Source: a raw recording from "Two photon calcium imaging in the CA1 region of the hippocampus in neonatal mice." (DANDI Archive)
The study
The authors image CA1 in awake, head-fixed mouse pups aged 5 to 12 days, in most sessions recording spontaneous movements at the same time, to ask how the activity of pyramidal cells and inhibitory interneurons relates to the pup's own movements and whether this changes with age.

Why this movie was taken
It is one of many recordings of spontaneous activity at different ages; this excerpt was not chosen for what it shows and may be uneventful. The pup is a GAD-Cre mouse at postnatal day 11, unanaesthetised during imaging. The view is the CA1 pyramidal cell layer. One grey panel shows GCaMP6s, virally expressed in pyramidal cells and interneurons; brightening reports calcium rises. The tdTomato channel that identifies interneurons is not shown, so the cell types cannot be told apart by label. The clip lasts 59.36 s (168 frames, each an average of 3 raw frames, about 0.36 s apart), so faster changes are blurred. Pixels are nominally 1 µm. The authors corrected motion, but body movements can still shift the focal plane. Edges are trimmed, smoothing is light and contrast is fixed. One movement event is recorded: a startle at 7.8 s. No stimulus is given.

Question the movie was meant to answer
Which cells change in fluorescence during spontaneous activity, when, and does any change relate in time to the recorded movement?

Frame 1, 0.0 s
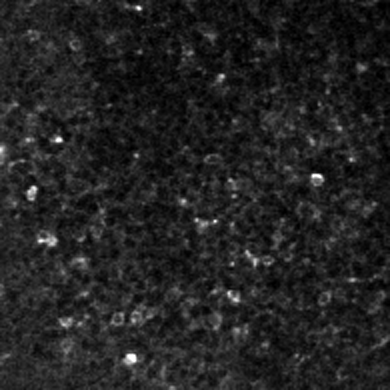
The tissue is the CA1 pyramidal layer of an awake eleven-day-old pup, where densely packed excitatory pyramidal cells share the plane with scattered GABAergic interneurons. When a neuron fires, voltage-gated channels admit calcium, which GCaMP6s binds and reports as a brightening that outlasts the spikes by a second or more. In younger rodents, startles and twitches are thought to send sensory feedback through entorhinal cortex that triggers hippocampal sharp waves (PMC10217913). That coupling is reported to weaken as somatic inhibition matures, yet at P10 to P12 CA1 still alternates between near-silence and network bursts (PMC9762703). The recording asks which cells fire spontaneously, and whether any do so around the single startle at 7.8 s.

At this moment the network is partly active: dozens of somata, many of them faint rings, stand out from the neuropil, without field-wide synchrony. The rings are expected when GCaMP fills the cytoplasm but is excluded from the nucleus, so these nuclei look healthy. A few somata and short process-like segments are much brighter. They may be firing, but could equally express more sensor, hold high resting calcium or, where the soma looks filled, be unhealthy; one frame cannot separate these. Without tdTomato, I cannot tell which are interneurons.

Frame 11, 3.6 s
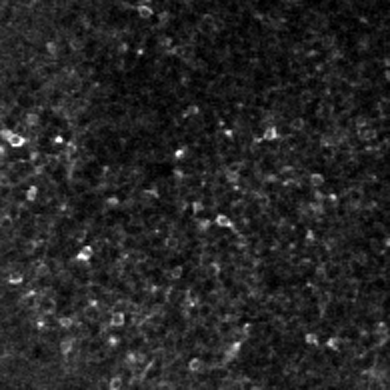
CA1 passes from a brief lull into a broad, staggered recruitment before the recorded startle. Several neurons bright at the start, including a filled-looking soma low in the layer, fade by about 1.8 s, so they were probably in the decay of calcium transients. From about 2.1 s, widely spaced somata brighten in different frames, mostly as rings, and by 3.6 s about five times as many stand out as in the lull; two intensely bright groups near one edge appear only after 2.8 s. Calcium therefore rises within a frame or two and falls over a second or more, as expected when short spike bursts load GCaMP6s.

Two bright somata on that side keep their place and most of their brightness, which argues against a large focal shift and suggests strong expression or high resting calcium. Recruitment spread over about 1.5 s fits growing shared drive, perhaps from CA3 or entorhinal input, or recurrent excitation, rather than one synchronous volley. No movement is recorded here, so feedback from the startle cannot explain it.

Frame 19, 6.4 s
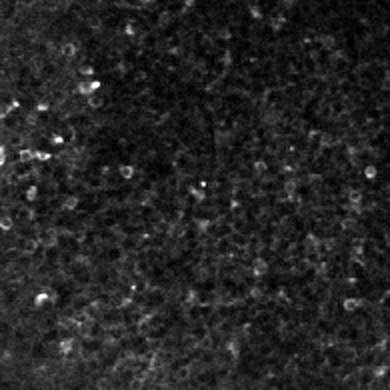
CA1 stays broadly active while the set of firing neurons turns over, with only a slight dip before the next cells join. Most cells bright at 3.6 s, including the pair near the edge and the pair lower in the layer, lose about half of their rise within a second and most of it by 5.3 s. Transients across this field fade at much the same rate, so calcium clearance and GCaMP6s unbinding after short spike bursts are enough to explain it.

New cells join one after another: one soma lights up near the same edge at 5.0 s, a neighbour builds from 5.3 to 6.4 s, and several rings plus a very bright soma lower down appear by 6.4 s. New transients are spread evenly across the layer, so afferent input is probably not confined to one patch. The two persisting somata keep their place; the upper changes little, while the lower dims by about a third, so its calcium is probably not constant.

The renewed firing precedes the recorded startle by over a second, so it cannot be feedback from that movement.

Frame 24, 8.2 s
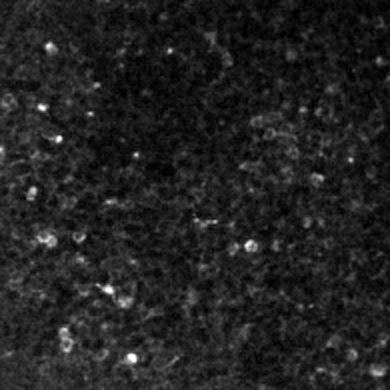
CA1 keeps recruiting neurons one after another across the startle at 7.8 s, at no higher rate than in the seconds before it. Before the movement, a soma low in the layer brightens abruptly at 6.8 s and then dims, a nearby ring follows at 7.1 s, and a soma higher up lights by 7.5 s. The crescent-shaped soma bright at 6.4 s fades over about 1.4 s, as expected for calcium clearance and slow GCaMP6s unbinding.

In the frame of the startle a pair of rings near the centre lights up, one brightening further by 8.2 s. The filled-looking soma at the lower border, also bright as the clip began, nearly triples in brightness from 7.5 to 8.2 s, and a cluster below the persisting somata builds over the same frames. These cells could be responding to movement feedback, but spontaneous firing at the same rate would look similar. A small soma with a tapering process was already partly up at 7.5 s, so its rise probably began before the startle. Its shape alone does not make it an interneuron.

Several landmark somata hold position, arguing against a large shift. GCaMP6s rises slowly, so the next second is the better test.

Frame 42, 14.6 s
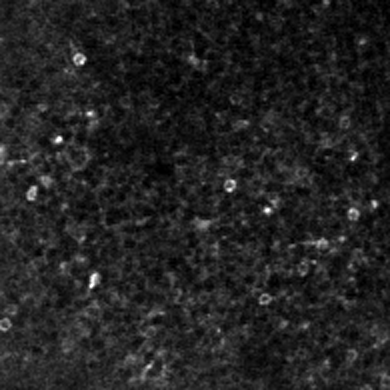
CA1 gains a few intensely active neurons just after the startle, then almost stops recruiting for about 3.5 s. The expected second brings no network-wide burst: at 8.5 s a soma beside the central ring pair leaps to near the top of the display range within one frame, a ring at the edge near the persisting somata lights up, and the lower persisting soma brightens. The central ring itself has already peaked at 8.2 s. New transients at 8.5 s are only slightly more numerous than before the startle, and from 9.2 s almost none begin. The intense soma falls by half only after about 3 s, a prolonged decay that suggests strong spiking followed by slow calcium clearance.

The two persisting somata stay visible through the lull, making loss of focus an unlikely cause. Somatic inhibition is rising at this age, and a lull after movement could reflect it. However, a shallower lull occurred at 1.8 s without movement, so one event cannot establish the link.

Many scattered cells reappear by 13.2 s, and crisp rings across the layer by 14.6 s, almost 7 s after the startle, probably from renewed spontaneous drive rather than direct feedback.

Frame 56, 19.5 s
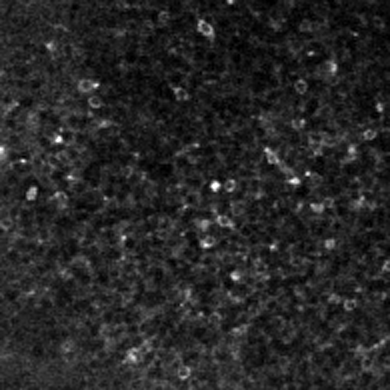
CA1 recovers from the lull into a broad, sustained recruitment that widens in two steps, to a first crest at 16.7 s and past it by 19.5 s. Cells keep turning over within it: a low soma bright at 14.6 s fades by half in about a second and is near baseline by 16.4 s, while a bright upper soma appears by 17.1 s and fades through 19.5 s, consistent with calcium clearance after a short spike burst.

The central ring peaks at 14.9 s, fades by 17.8 s, then returns at 19.2 s in the same place, so individual neurons probably fire repeatedly rather than once. At 18.5 s the lower-border soma that rose at the startle fires again, together with several distant structures that also lit then, this time with no movement. By 19.5 s a filled-looking neighbour of the central ring is bright, and a ring-shaped soma joins a bright spot through an elongated process, perhaps calcium in one neuron's dendrite, though two overlapping cells could look alike.

The two persisting somata stay in place, so focal drift is an unlikely cause of this turnover. With no new movement recorded, ongoing spontaneous input, perhaps from CA3 or entorhinal cortex, is the likelier drive.

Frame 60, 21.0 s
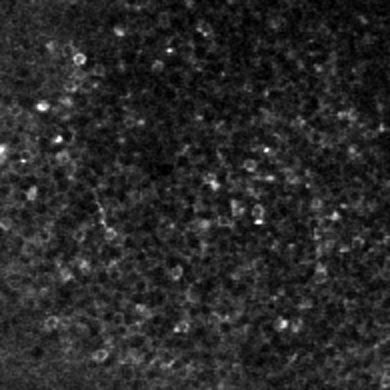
CA1 continues to widen its recruitment to its broadest so far, although neurons still start in staggered order rather than together. The filled-looking cell near the centre stays bright through 20.3 s, then dims as an adjoining ring lights by 20.6 s. The upper ring fades more gradually, as expected from calcium clearance. New cells join in turn: above the persisting somata a ring builds from 20.3 to 21.0 s and a filled soma below it from 20.6 s, while a ring with a bright basal spot appears near the centre by 21.0 s.

Below the persisting somata, a ring-shaped neuron is bright by 20.3 s, and a thin, beaded process touching it emerges at 20.6 s and is clearest at 21.0 s, as the soma dims. A backpropagating spike travels in milliseconds, so this lag suggests later dendritic calcium entry, a slight focal change or another cell's neurite.

The earlier ring-to-spot link weakens: its process fades by 20.3 s while a spot by the ring persists, so two cells remain possible. Growing shared input or recurrent excitation could sustain the widening; no new movement is recorded.

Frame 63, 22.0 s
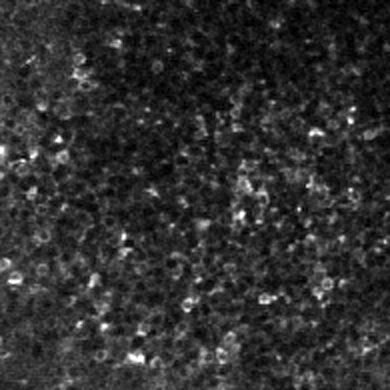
CA1's already broad recruitment jumps to a sharp peak at 22.0 s, with more new transients beginning in that frame than in any before it. At 21.3 s a ring low in the centre flares and then fades, while a filled soma at the lower border and a ring to its side light up and stay bright. Two more somata follow by 21.7 s, and by 22.0 s many scattered somata brighten within one frame, including clustered neighbours near the centre and along the lower border. There the soma that fired at the startle lights up beside the filled one.

This build-up followed by a jump suggests that shared input or recurrent excitation is briefly synchronising part of the network, though most cells remain dim. Bursts in which a minority of cells take part are typical of CA1 at this age (PMC9762703). The tissue holds its lateral position, but a small change in depth cannot be excluded. The startle was 14 s earlier and no other movement is recorded, so spontaneous drive is more likely than movement feedback.

The beaded process and the ring at its end dim together from 21.3 s, which favours one neuron and its neurite.

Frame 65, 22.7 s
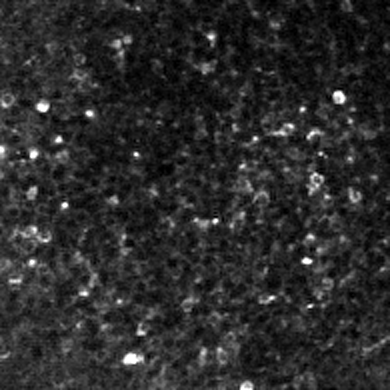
CA1's synchronous peak starts to narrow within 0.7 s, while a smaller set of neurons becomes intensely active. Many somata lit at 22.0 s, including the central cluster, are already dimmer by 22.7 s, although far more remain lit than in any earlier lull. From 22.0 to 22.4 s a ring-shaped soma high on the side away from the persisting somata, a filled-looking soma just above them and a compact cell lower down brighten sharply. The filled-looking soma at the lower border, the ring at the edge and several other structures that lit with the startle at 8.2 to 8.5 s fire again here, now without movement. Their late, shared timing could mean a common input or mutual coupling; if some are interneurons, they could be helping to end the recruitment.

The fading cells lose about half of their rise in a second, as transients do elsewhere in this field, so falling spike rates and calcium clearance explain it without a focal shift.

At 22.4 to 22.7 s, a soma lights together with a short tapering process, probably its dendrite. No new movement is recorded.

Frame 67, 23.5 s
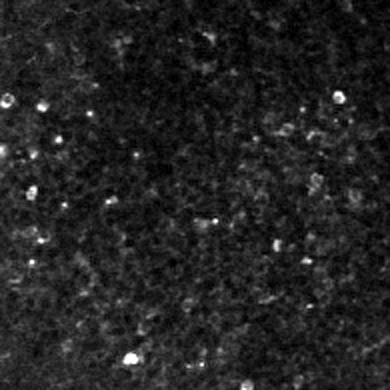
CA1 drains out of its broad recruitment into a partial lull, while a few neurons still start firing. Most cells lit at 22.7 s dim step by step over the next 0.8 s, including the ring with an attached lobe and its neighbour. The darker tissue between somata suggests that activity in surrounding axons and dendrites is falling too. The lobed ring keeps its outline as it fades, which fits calcium clearance and slow GCaMP6s unbinding better than a focal shift. The tapering process dims along with its soma, supporting its identity as that cell's dendrite.

Against this decline, the soma near the centre that flared after the startle lights up again by 23.1 s and brightens further, now narrower and dimmer than before. Its return in the same place without a movement shows that this cell does not need one to fire. Near the persisting somata, the edge ring that also lit after the startle intensifies. These late joiners argue against uniform network silencing. Feedback inhibition or waning afferent drive could explain the lull; with no new movement recorded, neither needs a movement trigger.

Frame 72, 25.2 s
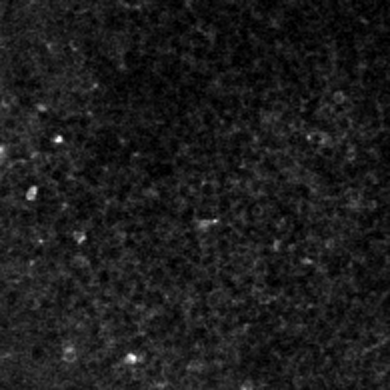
CA1 sinks into a deeper lull as calcium from the preceding recruitment clears and few neurons start firing. The ring-shaped soma high on the side away from the persisting somata and the edge ring opposite fade steadily over about 1.7 s while holding their positions. This fits calcium extrusion, buffering and slow GCaMP6s unbinding better than a focal shift, as does the persistence of the two bright somata. The filled-looking soma at the lower border dims but stays bright. It was much dimmer before the recruitment, so stronger or longer firing is a likelier reason than a high baseline.

Firing does not stop entirely: a ring near the lower border lights up within one frame at 24.2 s, with a short process that is probably a proximal dendrite, and then fades. Another soma above it appears by 24.9 s and brightens to 25.2 s.

This lull, with no new movement recorded, resembles the one at 12.4 s, which weakens the case that the earlier one was specifically startle-driven. Reduced afferent drive or feedback inhibition could produce both.

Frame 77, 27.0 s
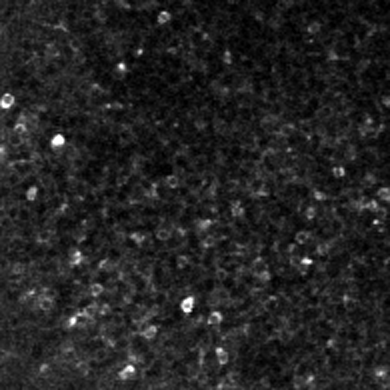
CA1 climbs out of its lull into another broad recruitment, about 5 s after the peak at 22.0 s. The lull holds to 25.9 s, with one ring low in the centre lighting at 25.6 s and quickly fading. From 26.3 s a few lower rings light up, more join by 26.7 s, and by 27.0 s rings and the tissue between them are brighter across much of the layer. One ring faint at 26.7 s becomes intense by 27.0 s, and the edge ring that faded earlier brightens again in place, so it probably fires repeatedly.

This 0.7 s build-up suggests growing shared input or recurrent excitation, possibly several brief events blurred together. Crisp rings with dark nuclei, in unmoved positions, favour real firing over a focal shift.

The upper of the two persisting somata enlarges and brightens from 25.6 to 25.9 s, while the rest of the network is quiet, and stays bright; the other barely changes. High expression alone therefore cannot explain the upper one. With no new movement recorded, spontaneous drive is likelier.

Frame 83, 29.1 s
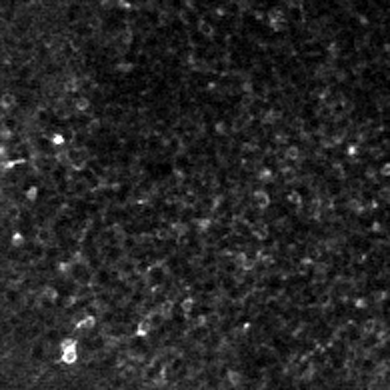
CA1 holds its recruitment at a broad plateau from 27.4 s through 29.1 s, with new neurons continually replacing those that fade. The intense soma low in the centre fades over about 2 s without moving, and its dark nucleus becomes clearer as the cytoplasmic signal falls. This suggests calcium clearance and slow GCaMP6s unbinding, rather than a filled, unhealthy cell. The steady number of lit cells despite such fading means that spiking keeps spreading to others, as ongoing shared input or recurrent excitation would allow.

Near the lower border, a soma lights abruptly at 27.4 s. An adjoining ring emerges from 28.4 s and matches it by 29.1 s. Successive recruitment of neighbours could reflect shared input or chance; it does not establish a synapse. A ring with a bright basal spot peaks at 28.8 s as another, with a tapering process, begins to brighten.

The upper persisting soma stays bright and gains a short lobe from 27.4 to 28.1 s. Its brightness then begins to fall, suggesting a long calcium transient on a high baseline, although the lobe may be an overlapping neurite or cell. No new movement is recorded.

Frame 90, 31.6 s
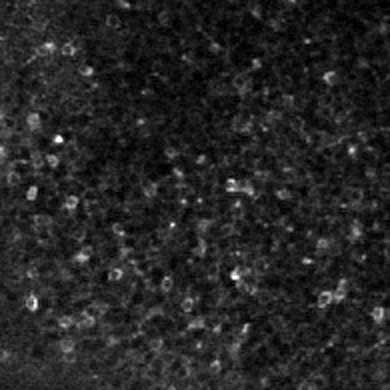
CA1 lets its plateau sag after 29.9 s, then widens recruitment again by 31.6 s. The dip at 30.6 s is shallow: many times more cells stay lit than in the lull at 25.2 s, so firing is reduced rather than stopped. The lower-border pair fades gradually, its lower ring losing about half of its rise in roughly a second and still visible at 30.6 s, as calcium clearance predicts.

By 30.9 s, a ring and a compact soma near the centre are intense, and a ring on the side away from the persisting somata lights up. Others join at 31.3 s, including one low on the persisting somata's side that brightens further. By 31.6 s, many scattered rings are lit, and both the central ring and the far ring gain a bright neighbour. This staggered build-up fits growing shared input or recurrent excitation better than one synchronous volley.

Recruitments gathering near 22.0, 27.0 and 31.6 s hint at a slow network cycle of roughly 5 s, but three cannot establish a rhythm, and the last dip barely separates two of them. No new movement is recorded.

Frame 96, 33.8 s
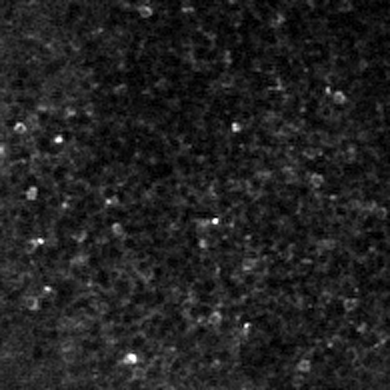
CA1's recruitment crests at 32.0 to 32.3 s and thins to about half by 33.8 s, while a few strongly active structures fire late in the decline. Most rings low in the centre fade between 32.3 and 32.7 s; the bright ring low on the persisting somata's side dims more gradually. Both lie within the range of transient decays in this field, so calcium clearance and slow GCaMP6s unbinding can account for them.

New activity is staggered: a compact soma above the centre becomes intense by 32.3 s and the filled-looking soma at the lower border by 32.7 s. Within the same 0.7 s, several distant rings and small bright structures, perhaps somata or neurites, light with it. They include sites that fired with the lower-border soma at 8.2 and 22.4 s, so the same scattered set seems to return as a recruitment wanes.

Waning drive or feedback inhibition could end the recruitment, and late-firing cells would be candidates for the inhibition if they proved to be interneurons. The two persisting somata stay in place, though they cannot exclude a small focal shift. No new movement is recorded.

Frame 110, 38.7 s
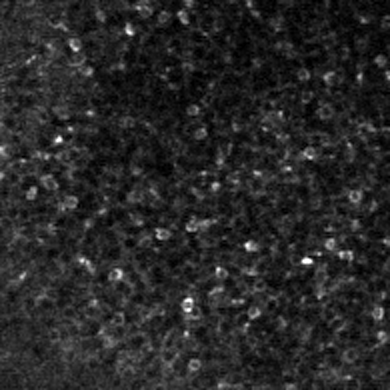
CA1 empties into one of its deeper lulls by 35.2 s, then recovers in two steps: a broad plateau by 37.0 s and a sharp widening at 38.7 s. The filled-looking soma at the lower border dims steadily in place through the lull, as calcium clearance predicts, and the two persisting somata stay visible, so loss of focus is an unlikely cause.

Recruitment is staggered. High on the persisting somata's side, a ring lights by 36.3 s and its neighbour becomes much brighter by 37.0 s. A lower ring active at 36.3 s dims, then brightens again by 38.7 s, suggesting repeated firing, while another peaks near 38.0 s and fades as new rings appear. Between 37.0 and 38.4 s the number of lit cells barely changes, so newcomers only replace those fading; at 38.7 s many more join in one frame. Growing shared input or recurrent excitation could supply both the plateau and the jump.

The gap since the previous recruitment is about 5 s, but this one takes far longer to reach its peak, weakening the case for a regular cycle. No new movement is recorded, making spontaneous drive likelier.

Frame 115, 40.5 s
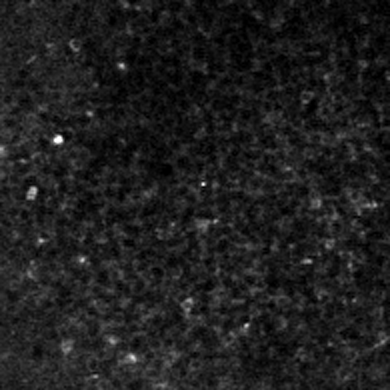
CA1's recruitment stays at its widest through 39.1 s, then collapses within 1.5 s into a brief, incomplete lull. At 39.1 s new rings light up on the side away from the two persisting somata, and another low in the layer appears in line with a bright spot. The ring fades sooner than the spot, so soma and proximal dendrite is possible but unproven.

Cells still join at 39.5 s, but from 39.8 s almost none do. A compact soma on the far side dims steadily, and a ring low in the centre stays bright to 39.8 s before fading. These graded declines in place fit calcium clearance after firing falls. Signal between somata falls too, suggesting less activity in axons and dendrites, perhaps from waning drive or feedback inhibition.

Firing does not stop: by 40.5 s an upper soma and two low ones light up, among them the filled-looking one at the lower border. The upper persisting soma enlarges and brightens as the population fades, as it did in the 25.9 s lull. It may fire out of step with its neighbours, though a slight focal change could contribute. No new movement is recorded.

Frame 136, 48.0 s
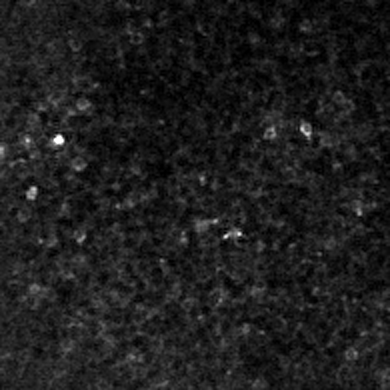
CA1 leaves its lull quickly for a looser recruitment that is widest near 42.3 s, lingers with scattered rings to about 46 s, then quiets towards 48.0 s. It never gathers as sharply as those at 22.0 or 38.7 s. Its early return and slow ending further weaken the idea of a 5 s cycle; irregular shared input or recurrent excitation is likelier.

The lower-border soma already lit at 40.5 s is intense from 40.9 to 43.0 s, suggesting a longer spike burst. The edge ring and other scattered structures that fired with it at 8.2 and 22.4 s join between 40.9 and 41.6 s, this time as a recruitment begins rather than ends. Above the upper persisting soma, a filled-looking cell peaks near 44.1 s and its neighbour near 45.1 s, perhaps through shared input. Both fade by 46.9 s.

The upper persisting soma brightens again at 46.2 to 46.6 s as the population quiets, whereas the lower one rises at 41.6 s with the lower-border set and dims by 48.0 s. Opposite changes in two nearby cells are hard to explain by expression alone, although focal tilt could contribute. At 48.0 s two rings on the far side show that firing continues, with no new movement recorded.

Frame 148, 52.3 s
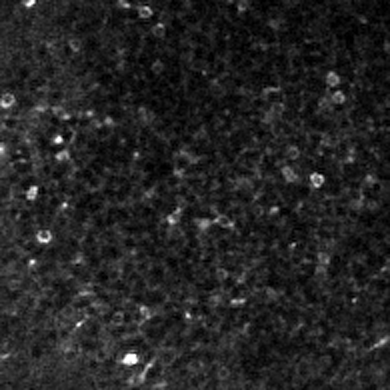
CA1 climbs from its lull into a broad recruitment that peaks at about 50.5 s and is already thinning by 52.3 s. Few cells are lit at 48.7 s; by 50.1 s many small somata and spots brighten. Two adjoining rings low in the layer light by 50.8 s and fade together, whereas high on the far side a ring peaks by 51.5 s as its neighbour follows by 52.3 s. Shared input or recurrent excitation could explain both patterns.

As the recruitment wanes, the filled-looking soma at the lower border jumps from dim to intense at 51.9 s, and the edge ring, a far-side ring and other scattered sites that fired with it before light by 52.3 s. The same late, scattered set therefore returns again without movement.

At the lower border, a compact body brightens at 49.4 s and an adjacent process becomes intense by 50.1 s, then slowly dims. This is probably one neuron and its dendrite, though the connection is unproven.

The upper persisting soma dims steadily from about 48 s, before the recruitment builds, so slow decay of its own transient explains this better than a response to the population. No new movement is recorded.

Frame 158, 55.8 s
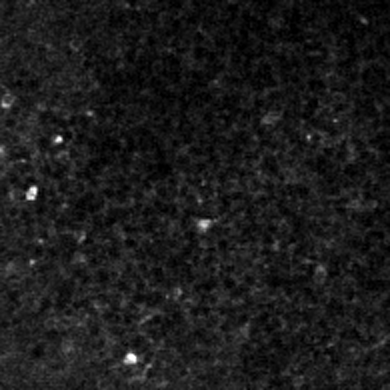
CA1's recruitment drains into another deep lull over about 3.5 s, while a small set of neurons stays strongly active. The number of lit cells halves by 53.0 s. The intense ring on the far side and the ring low on the persisting somata's side fade in place by about 54.0 s, as expected from calcium clearance once firing falls. The tissue between somata also darkens, suggesting less axonal and dendritic activity through waning drive or feedback inhibition.

The lower-border soma stays near its peak to about 55 s, far longer than its neighbours, so it probably keeps spiking as the network quiets. At 53.7 to 54.4 s the lower persisting soma, the edge ring and small scattered structures brighten with it, as they did around 8.5 and 22.4 s. The upper persisting soma barely changes, so the two persisting somata seem to follow different inputs.

Scattered firing continues: a small soma low in the centre lights by 54.7 s and fades by 55.8 s. Beside the filled-looking central soma, two spots flare at 53.0 to 53.3 s, possibly dendritic segments or varicosities. The lower-border process flares again at 53.3 s with nearby neurites, so a slight focal shift may contribute. No new movement is recorded.

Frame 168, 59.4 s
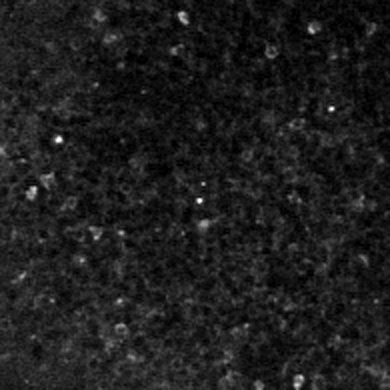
CA1 sinks further into its lull, reaching its quietest of the whole clip near 57.6 s, then begins a modest recruitment still under way as the clip ends. The lower-border soma and the filled-looking central soma dim in place, as calcium clearance predicts. The upper persisting soma stays bright, making gross loss of focus unlikely.

The recovery is staggered over about a second: scattered rings light by 58.3 s, mostly low on the side away from the persisting somata, then rings high on that side by 58.6 s, and a few more across the layer by 59.0 to 59.4 s. Far fewer cells are lit than at earlier peaks, and the clip ends too soon to show whether they would grow into one. Growing shared input or recurrent excitation again fits better than one volley. Two compact spots above the central soma light in turn, one by 58.3 s and the other by 59.0 s, while that soma does not brighten. They may be neurites or varicosities of other cells.

With only one recorded startle, these repeated recruitments point to spontaneous drive, but the clip cannot test movement coupling.

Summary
CA1 in this P11 pup alternates between broad recruitments and near-silence. Spikes admit calcium, GCaMP6s reports it within a frame or two, and a typical transient loses half its rise in about a second as calcium is cleared. Recruitment was already broad from 2.5 to 8.5 s, before and across the 7.8 s startle. Almost no cell then started firing from 9.2 to 12.8 s. Activity rebuilt from 13 s to the sharpest peak, at 22.0 s, and was broad again at 27.0 to 29.9, 31.6 to 33.1, 37.0 to 39.5 and 49.8 to 51.5 s, with looser activity near 42 s and a modest start at 59 s. Deep lulls fell near 12.4, 25.2, 35.2 and 57.6 s. The staggered build-ups fit growing shared input or recurrent excitation; waning drive or feedback inhibition could end them. Most cells stayed dim even at the peaks, which matches network bursts described at this age, when CA1 swings between silence and bursts every 2 to 10 s (PMC9762703). The field hardly moved sideways; small changes in depth cannot be excluded.

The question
The movie answers this partly. Many scattered somata change, mostly as rings with dark nuclei, at staggered times. The startle brought no network-wide rise: new transients at 7.8 to 8.5 s were about as frequent as in the seconds before. A few cells did rise sharply then, notably the lower-border soma, an edge ring and a soma near the centre. Each fired again later with no recorded movement, so the startle was not required. The lull after the startle resembles the later ones, and in another pup aged P12 overall activity fell after one startle but rose after another. One startle therefore cannot establish a link, and spontaneous drive is likelier for the recruitments. Without tdTomato, pyramidal cells and interneurons cannot be compared.

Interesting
1. Recruitments return irregularly, about 4 to 12 s apart. They could follow slow changes in entorhinal or CA3 input, sleep-wake state, or the network's own instability. I am fairly sure they are neural, since landmark somata persist through the lulls. Longer recordings with field potentials, muscle tone and a motion-insensitive reference channel would test this.

2. A scattered set of about eight to ten structures, some over 200 µm apart, repeatedly fires with the lower-border soma: at about 8.2, 18.5, 22.4, 32.7, 41 and 52 s, though not every member joins each time. So many matching time courses are not expected by chance. Four of the six events come as a recruitment gives way to a lull, so they might be interneurons that help end it, cells sharing one input, or in part neurites of the same cells. I am confident of the co-activity but not of its cause. The tdTomato channel would give the cell types, and silencing these cells would test whether lulls depend on them.

3. The two persisting somata are not simply steady. The upper makes three slow transients, from 25.6, 40.5 and 46.2 s, each starting in a lull or a decline; the lower brightens with the late-firing set near 8.5, 23.1, 41.6 and 54.0 s. They could be interneurons with different inputs, or highly expressing or unhealthy cells. The tdTomato channel, nuclear filling in a z-stack, and targeted electrical recording would separate these.

